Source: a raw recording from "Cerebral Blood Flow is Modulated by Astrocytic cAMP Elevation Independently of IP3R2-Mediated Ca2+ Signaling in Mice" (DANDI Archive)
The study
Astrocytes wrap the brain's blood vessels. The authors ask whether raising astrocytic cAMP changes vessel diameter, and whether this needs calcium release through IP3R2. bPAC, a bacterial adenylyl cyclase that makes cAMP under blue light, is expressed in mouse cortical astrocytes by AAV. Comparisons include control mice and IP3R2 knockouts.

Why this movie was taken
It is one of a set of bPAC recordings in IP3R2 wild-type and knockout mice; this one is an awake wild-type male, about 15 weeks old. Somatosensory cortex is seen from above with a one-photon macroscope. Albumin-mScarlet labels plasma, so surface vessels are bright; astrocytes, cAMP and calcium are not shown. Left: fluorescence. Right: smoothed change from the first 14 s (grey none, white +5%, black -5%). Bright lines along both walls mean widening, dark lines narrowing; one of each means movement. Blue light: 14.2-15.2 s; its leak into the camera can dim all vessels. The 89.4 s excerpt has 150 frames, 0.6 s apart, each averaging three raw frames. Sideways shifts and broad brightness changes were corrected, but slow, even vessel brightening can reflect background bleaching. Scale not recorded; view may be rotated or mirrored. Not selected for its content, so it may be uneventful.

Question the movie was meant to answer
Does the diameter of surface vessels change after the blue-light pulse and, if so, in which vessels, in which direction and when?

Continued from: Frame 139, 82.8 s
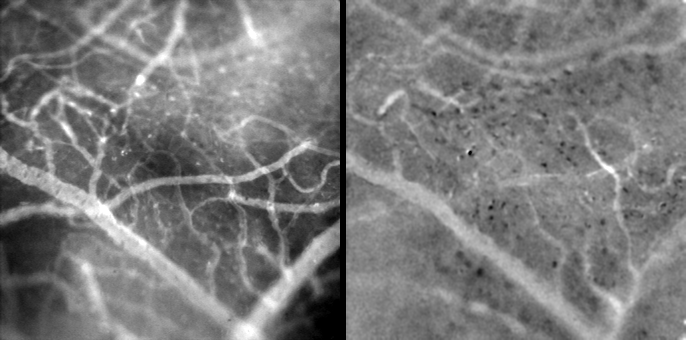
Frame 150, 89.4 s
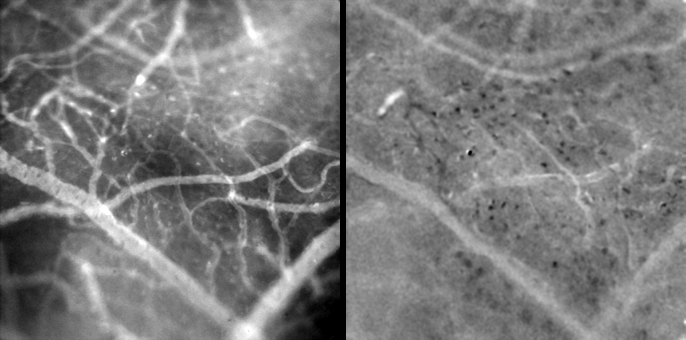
The artery ends the recording still oscillating, about 75 s after light onset, but only slightly. The faint dilation at 84.0 s, under 2%, fades as smooth muscle probably regains tone, leaving dark wall lines by 87.0 s and a vessel about 4% narrower than at rest. Paired bright walls then return along its middle and far course by 89.4 s, with about 2% widening. These swings match those before the pulse, so the artery has returned to its starting behaviour. Across the movie it never holds a new calibre. Irregular vasomotion, enlarged for a while by arousal or movement, is the better reading; one pulse and a short baseline cannot exclude a transient cAMP effect on amplitude.

The central tributary's dark column clears by 85.2 s. Plasma-rich blood then fills it at 86.4 s, empties into the confluence at 87.0 s and gives way to another dark column. A new stream has passed the artery by 89.4 s. In its neighbour, a bright front crosses the artery between 86.4 and 87.0 s. The looping network also fills at 86.4 s, while the artery is narrowing, so this filling needs no preceding large dilation.

The large trunk stays diffusely bright. A broad, blurred vessel carries two bright bands, so slow widening there is possible, but focus or bleaching could contribute.

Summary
Arterial smooth muscle sets the calibre of the long surface artery, while small veins carry blood from the cortex into two large trunks. Before the light, the artery already swung by about 4% either way. Three large dilations followed, peaking at 15.6 s (about 16%), 28.8 s (17%) and 40.2 s (21%). Each collapsed within about 2 s into a constriction of about 5% (17.4-18.6, 31.2-33.0, 42.0-45.0 s). A far-side arteriole joined all three. Between the last two, a 5% dilation at 35.4 s had returned to baseline by 37.2 s. From 48 s the swings shrank to 7% or less and ended about as small as before the pulse. The curled side branch brightened for long periods, but its width followed the artery.

The venous tributaries alternately brightened and darkened along their lumens, before and after the pulse. The central one changed contrast by tens of percent with little change in width, so this is mainly plasma-rich and red-cell-rich blood passing through. Irregular vasomotion enlarged by arousal or movement is the best reading, because the tissue moved at 15.0, 27.6-28.2 and 37.2 s, as or just before each large rise began. cAMP may have contributed.

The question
This movie answers partly. Diameter changes after the pulse in the long artery, its continuation, its side branch and a far-side arteriole. The direction alternates: dilation within about a second of the light, constriction at 17.4-18.6 s, then two more such cycles. The large dilations exceed the 14 s baseline, but none lasts. The trunks widen by no more than about 2-3%, near the arterial peaks; plasma along their walls or focus could contribute. Whether astrocytic cAMP caused or amplified the changes remains unanswered. Other recordings of the set argue against a specific immediate response: both IP3R2 knockouts examined also dilated after the light, by 14-19%, while three other wild-type recordings, one from this mouse, showed no dilation beyond baseline starting with the light. Those wild-type recordings reached 13-19% at other times, once before the pulse. There is no opsin-free control or behavioural record here.

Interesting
1. The three large dilations each begin with or just after tissue movement and collapse into constriction (15.6 to 17.4 s; 28.8 to 31.2 s; 40.2 to 42.0 s). This could be arousal-linked dilation with active rebound of smooth-muscle tone. I am sure of the sequence, not its cause. Faster imaging with pupil and movement tracking, plus smooth-muscle calcium, could test it.

2. Neighbouring venous tributaries fill out of phase, and a side branch can stay dark while its parent brightens (18.6, 41.4 s). They probably drain separate capillary territories with fluctuating haematocrit. I am fairly sure, because the central tributary's width barely changes as it brightens and dims. Labelled red cells imaged with plasma would confirm it.

3. The looping network fills as the artery returns from two of the large dilations (30.0, 41.4 s). Arterial dilation might push plasma-rich blood through the capillaries with a delay. Confidence is low: filling also occurred during a rise (38.4-39.0 s) and with the artery slightly narrowed (86.4 s). Cross-correlation over long unstimulated recordings, with two-photon flow measurements, could test this.

